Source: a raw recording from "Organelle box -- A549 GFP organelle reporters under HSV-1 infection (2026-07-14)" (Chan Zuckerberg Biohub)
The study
Live A549 human lung adenocarcinoma cells, each well carrying one GFP-tagged organelle marker, are left uninfected or infected with mCherry-tagged herpes simplex virus 1 (HSV-1) at MOI 3 and imaged every 3 h on a spinning-disk confocal.

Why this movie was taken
It is one of 18 uninfected control fields for this marker (wells A2, B2), to compare with 32 infected fields (wells C2, D2). No virus was added here. Four panels show one field: top left, GFP (archive's maximum projection, which may not span the cells' whole depth); top right, label-free phase, one plane; bottom left, the virus's mCherry channel, one plane; bottom right, Hoechst (DNA), one plane. The archive names the marker EDC4 (P-bodies), but this is doubtful: the pattern matches ATG101 (autophagosome formation sites) on its other plates, so two lines may have been swapped. Seven frames, at 0 to 18 h after virus was added to the infected wells; 0.351 µm per pixel. Contrast is fixed, with gamma 0.7 for fluorescence, and the brightest parts can saturate. Bleaching, drift and focus are uncorrected. Cells can move, divide or detach unseen between frames.

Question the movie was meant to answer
Without virus, how do the GFP marker, the cells and their nuclei look over 18 h, and does anything change?

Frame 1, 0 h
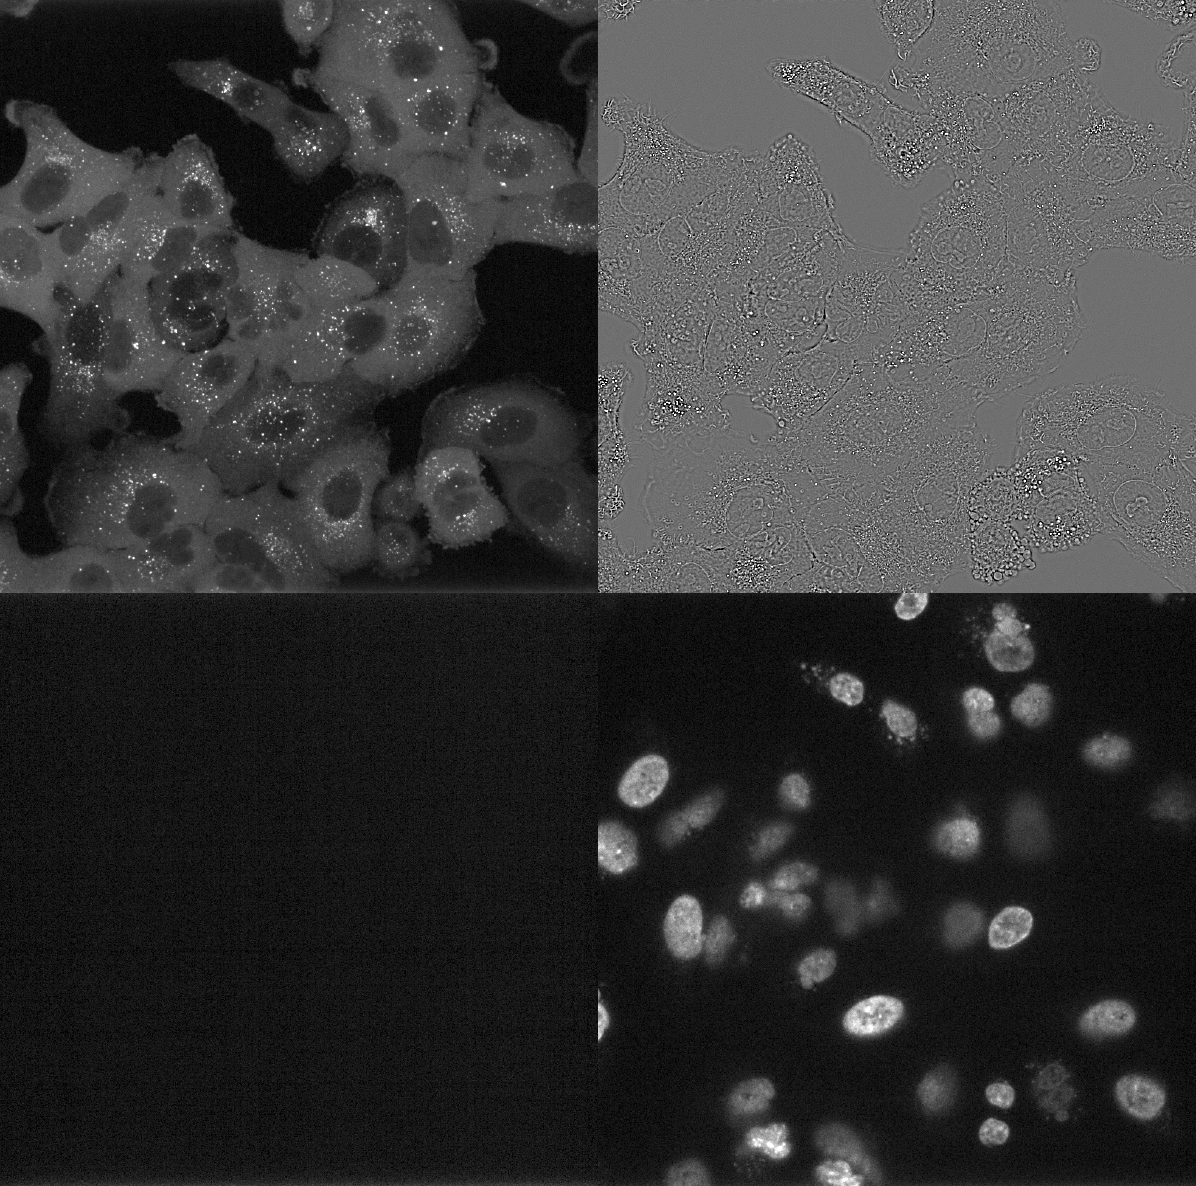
These are A549 lung epithelial cells growing in connected islands with cell-free gaps, and they set the baseline against which HSV-1's effects on the tagged organelle and the nucleus will be judged. The GFP-tagged protein is split between a soluble cytoplasmic pool and concentrated assemblies. It fills the cytoplasm, is largely kept out of the nuclei, and gathers in many small puncta, often clustered beside the nucleus. If it is EDC4, the puncta would be P-bodies, where mRNAs are decapped or stored; if ATG101, they would be sites where the ULK1 complex starts autophagosomes. The number, roughly 30 detectable puncta per nucleus, exceeds the handful of P-bodies counted in U2OS cells [PMC3534667], but cell type and overexpression could explain that, so this frame alone cannot settle which.

Puncta are already abundant without virus, though their number varies between cells, and the blank mCherry channel fits no infection. Most cells are spread and attached, with oval, textured interphase nuclei; dim, blurred ones may simply lie outside the Hoechst plane. Several nuclei are lobed or clustered, and some cells have Hoechst specks outside the nucleus, possibly micronuclei or dye trapped in lysosomes. Near the lower edge, a vesicle-laden, ragged body holds two faint nuclei facing each other across a GFP-bright seam, and beside it lie two small rounded cells with compact nuclei. These could be stressed cells or recently divided ones still re-attaching; one frame cannot tell. Such features cannot by themselves be blamed on HSV-1.

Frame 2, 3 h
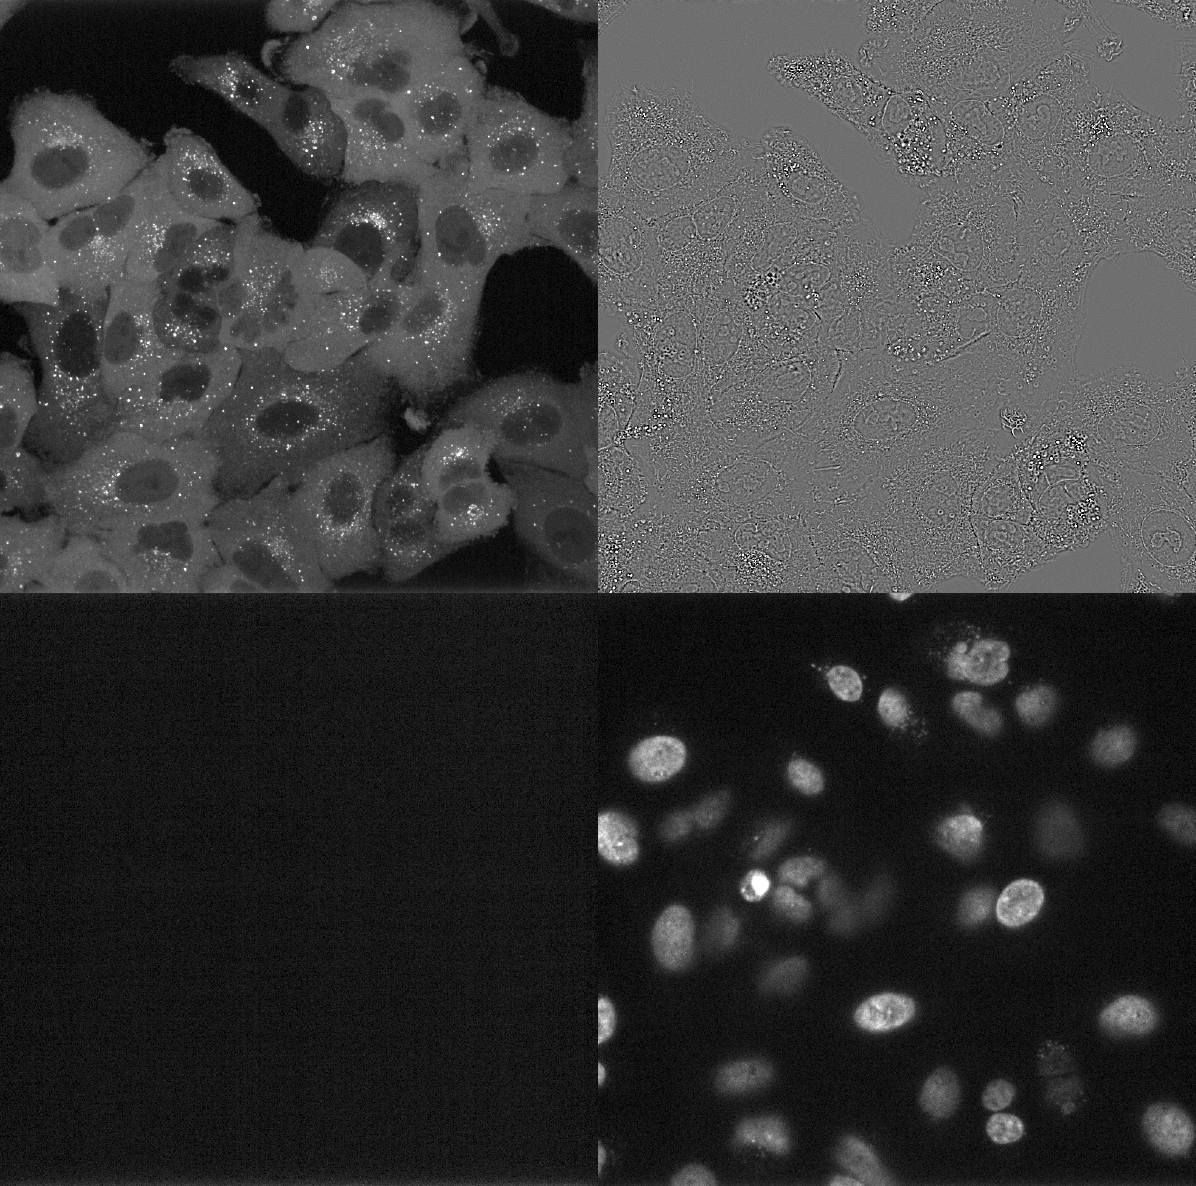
Without virus, the A549 sheet remains motile and mostly intact. Cells shift and flatten, raising their share of the field from about 70% to 80% and closing a small gap inside the island, and GFP puncta stay abundant beside a mostly cytoplasmic pool. The mCherry channel remains blank.

The clearest nuclear change is in one small nucleus beside the multilobed cluster: its DNA has collapsed into a very bright lump within a small body, and the cell contents around it look granular in phase. This is probably pyknosis in a dying cell or an engulfed fragment. Its neighbours keep ordinary chromatin, so this is local background death.

The two rounded cells and their ragged neighbour have spread rather than died, and the neighbour's outline is smoother. The pair's small, similar nuclei could be those of recent daughters re-attaching after mitosis, though no division was seen. The neighbour's two faint nuclei still face each other across a seam visible in both GFP and phase, so it may be a binucleate cell or a second pair of closely joined sisters.

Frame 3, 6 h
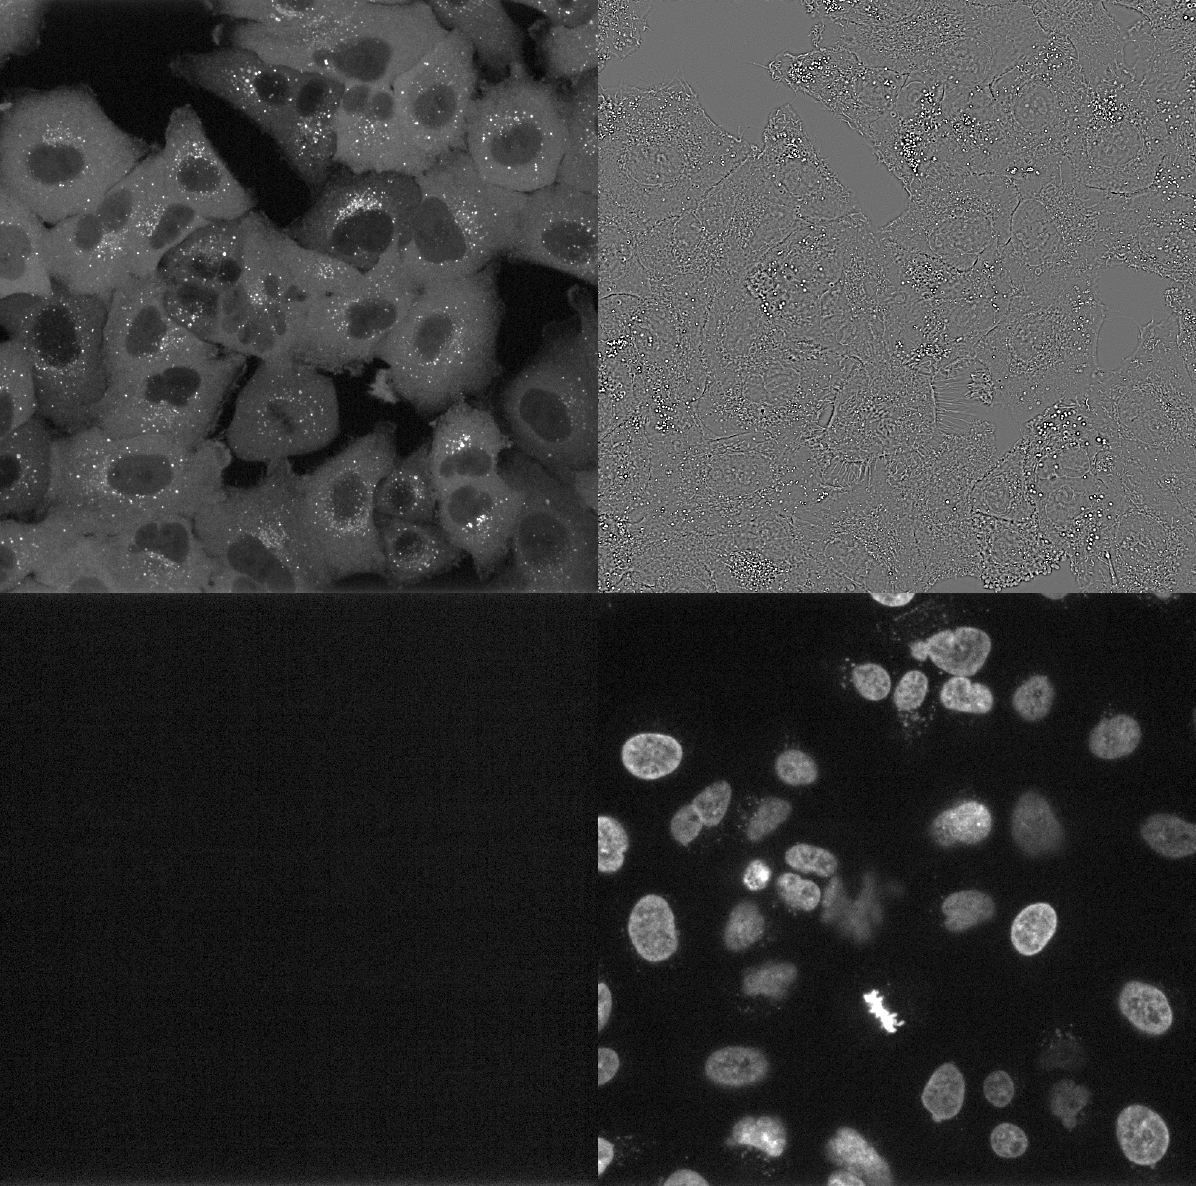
One A549 cell in the middle of the island has entered mitosis. The oval interphase nucleus of 3 h is now a compact, intensely Hoechst-bright bar with ragged chromosome arms, a metaphase plate (or late prometaphase) seen edge-on. The cell has drawn in its margins, leaving fine retraction fibres and new gaps beside its neighbours. The soluble GFP pool has entered the former nuclear space and surrounds the chromosomes, as expected once the nuclear envelope breaks down.

The puncta thin out and lose their cluster beside the nucleus, but they do not vanish: about 40 remain scattered through the cell, against about 90 at 3 h. The cell's footprint has also halved, so overlap in a thicker cell may explain part of the fall. In U2OS cells P-bodies become undetectable in mitosis [PMC3534667], and short-lived ATG13 puncta are repressed [PMC7138195]; so many survivors fit neither candidate neatly.

The collapsed DNA beside the lobed cluster now looks granular, with a lower peak but little less total signal, so it may be fragmenting or slightly out of focus; digestion is not shown. The vesicle-laden body still has two nuclei side by side. Many other nuclei look crisper, but this is probably focus; mCherry stays blank.

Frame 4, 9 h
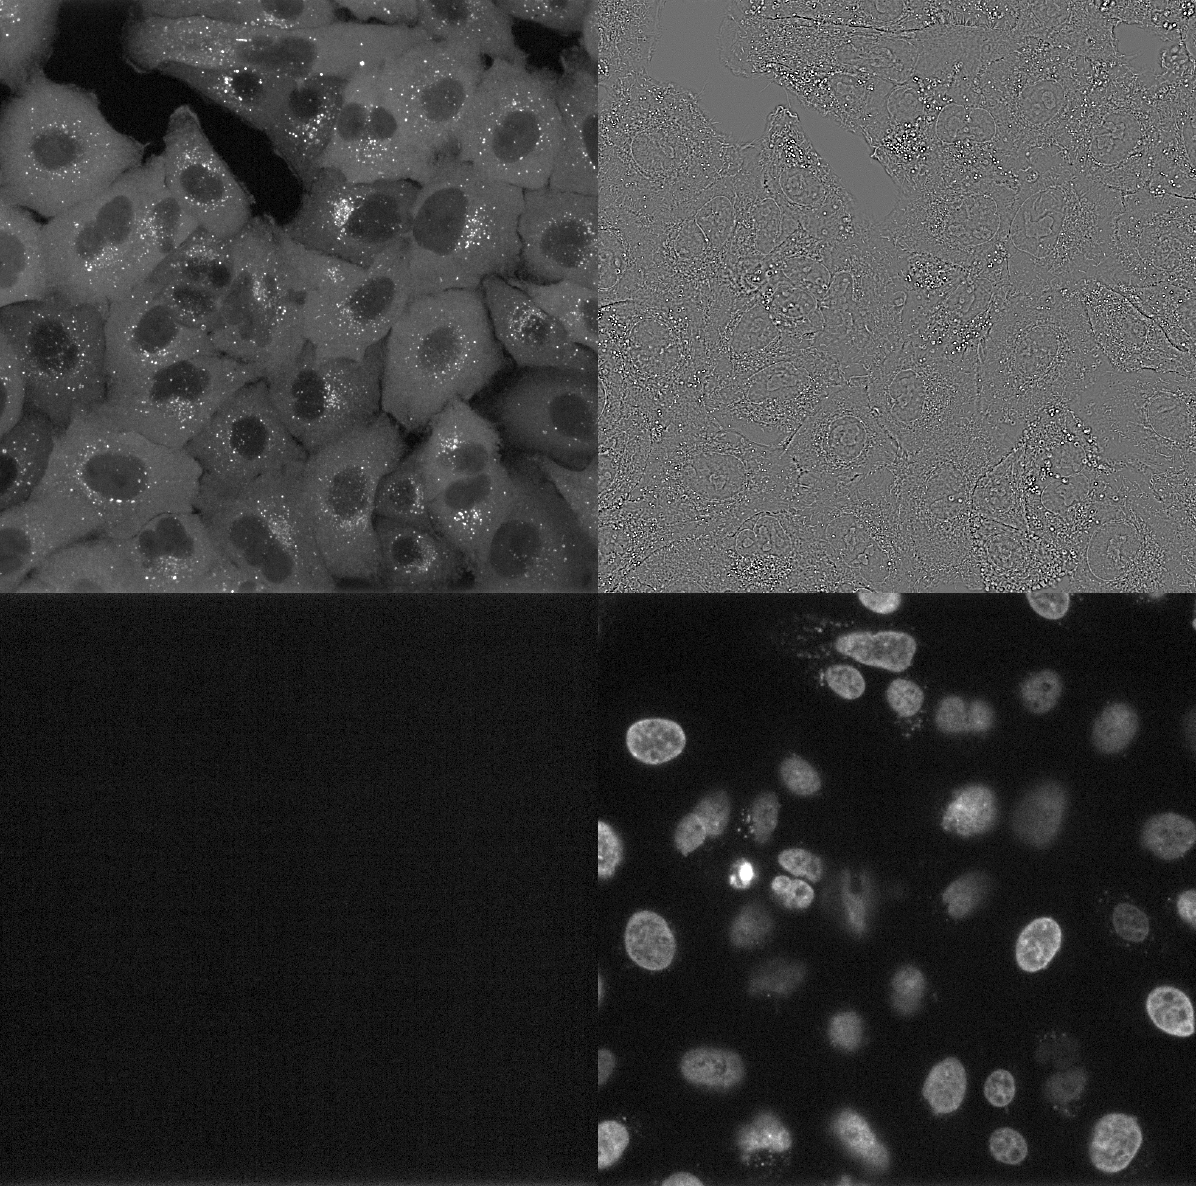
The cell caught in metaphase at 6 h has completed division. Two small, similar nuclei now lie on either side of the former plate, along the axis a spindle would have pulled on. Their chromatin has decondensed to interphase brightness, and both daughters have flattened, filling the gaps left by rounding. The GFP protein is again excluded from their nuclei, as expected once envelopes re-form. The daughters share about 80 puncta between them, close to the mother's number before mitosis and twice that seen in metaphase, and in one daughter they again crowd beside the nucleus. The mitotic thinning was therefore reversible, whether puncta re-formed or simply became easier to see in flatter cells.

The sheet also closes by migration: a puncta-rich cell with a ruffled edge, not visible at 6 h, now occupies the right-hand gap, probably having crawled in from outside the field, and the top cell has spread into open space, its nucleus elongating, probably stretched by the cytoskeleton.

The collapsed DNA looks like a bright, compact lump with a smaller fragment, though its total signal is much as at 6 h, so the DNA is repacked or better focused rather than increased. mCherry remains blank.

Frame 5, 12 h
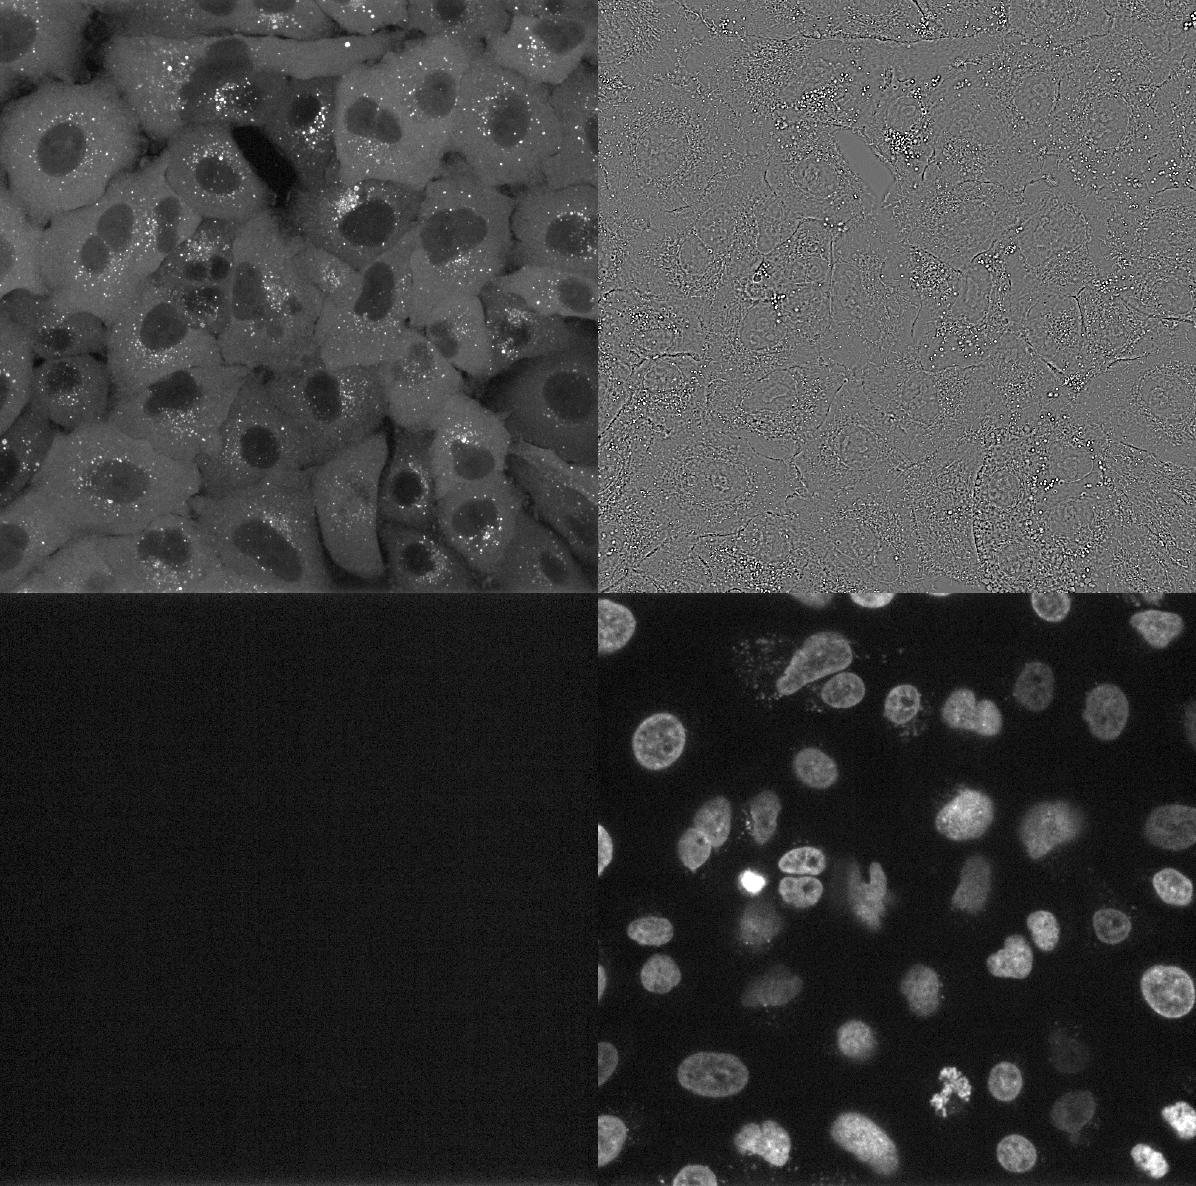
Cell division is now the main change: three A549 cells have probably divided since 9 h and a fourth is in mitosis. At the right of the island and at the left edge, single oval nuclei have each been replaced by two smaller ones with puncta-bearing cytoplasm. In the lower-right corner, a large nucleus has given way to two compact, Hoechst-bright ones, probably the most recent daughters. Beside the small-nucleus pair, another nucleus has become irregular, condensed chromosomes, fitting prometaphase. Its cell has narrowed and lost its GFP-free nuclear void. Its puncta have fallen from about 54 to 30, fainter on the whole but still grouped in the middle of the cell. Because the cell also covers about a third less area, this is a partial thinning, milder than a complete dispersal.

Spreading cells have nearly closed the upper gap, leaving a slit; the top cell's nucleus now tapers, probably under migration forces. The two faint nuclei of the vesicle-laden body have moved apart, each with its own group of puncta, so two adjoining cells are now more likely than one binucleate cell. The pyknotic lump persists and mCherry stays blank.

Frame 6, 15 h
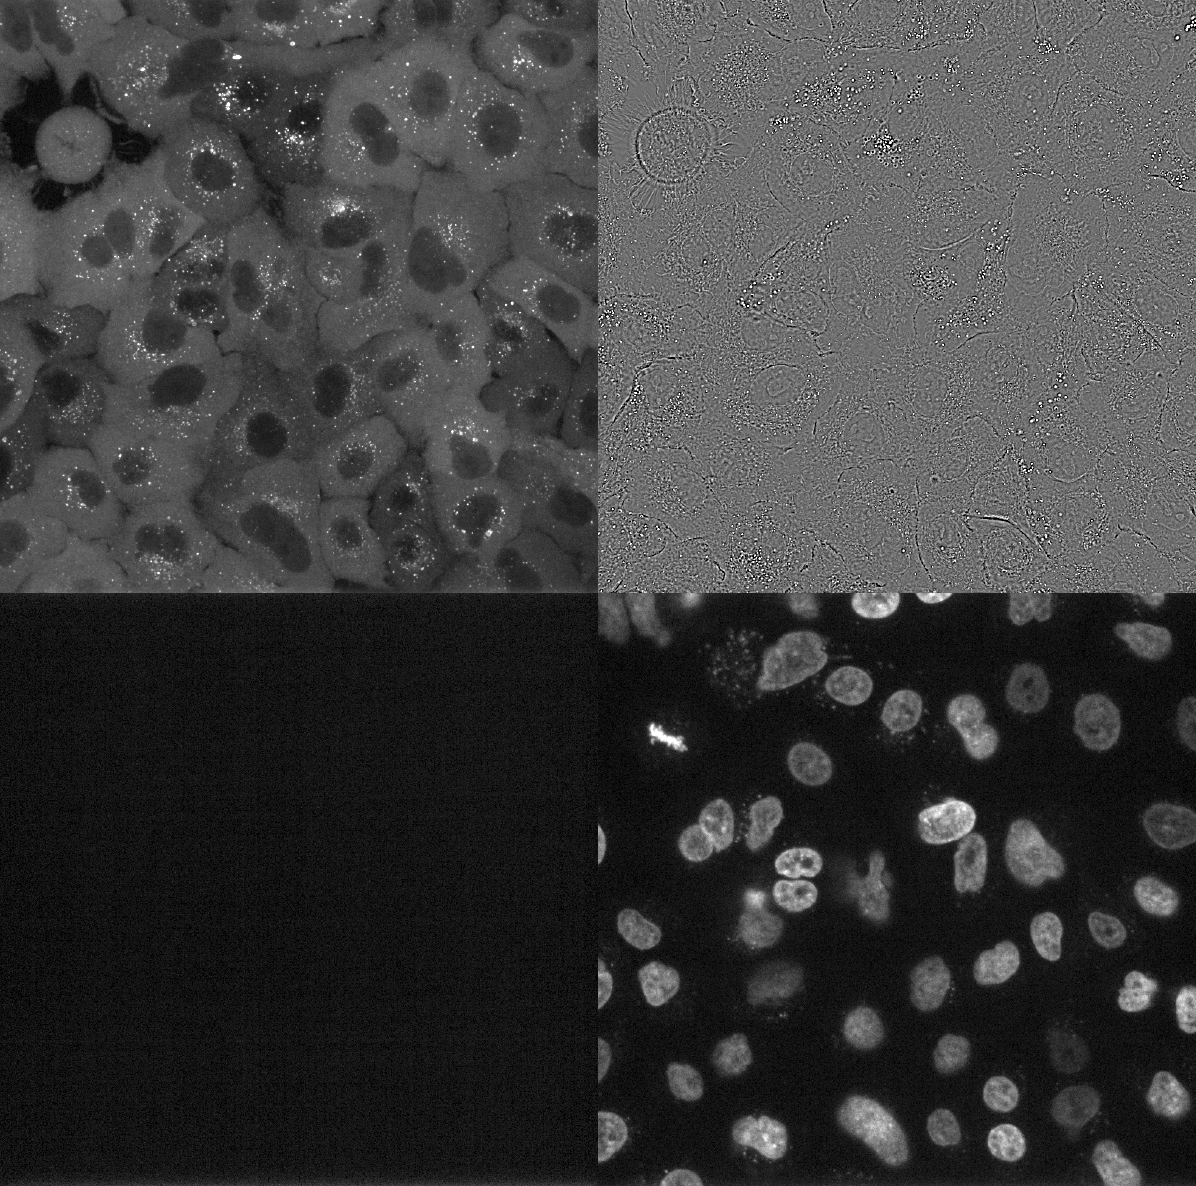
Division continues to pack the sheet. The prometaphase cell of 12 h has completed mitosis: two small interphase nuclei lie where its chromosomes were, GFP is again excluded from them, and the two daughters share nearly 50 puncta, close to the mother's number before mitosis. This is the second cell whose puncta thin in mitosis and recover. Large nuclei in the lower left and at the right edge have each been replaced by smaller pairs, probably through divisions missed between frames. The right-edge daughters are still compact and one is lobed, as nuclei re-forming after mitosis can be, while the lower-right daughters of 12 h have enlarged and decondensed.

In the upper left, a broad, puncta-bearing cell has entered mitosis, its chromosomes forming an edge-on plate, probably metaphase. It has rounded into a sphere held by retraction fibres, exposing substrate around it. This is the strongest loss of puncta seen: about 15, mostly faint, remain of nearly 60, and the diffuse GFP is no brighter than before. Real dispersal is likely, but puncta outside the projected depth of a tall, rounded cell could also go unseen.

Elsewhere, spreading cells have closed the upper slit. The pyknotic lump has become dim and blurred while the nuclei beside it stay sharp; it may be being digested or have moved out of the plane. mCherry stays blank.

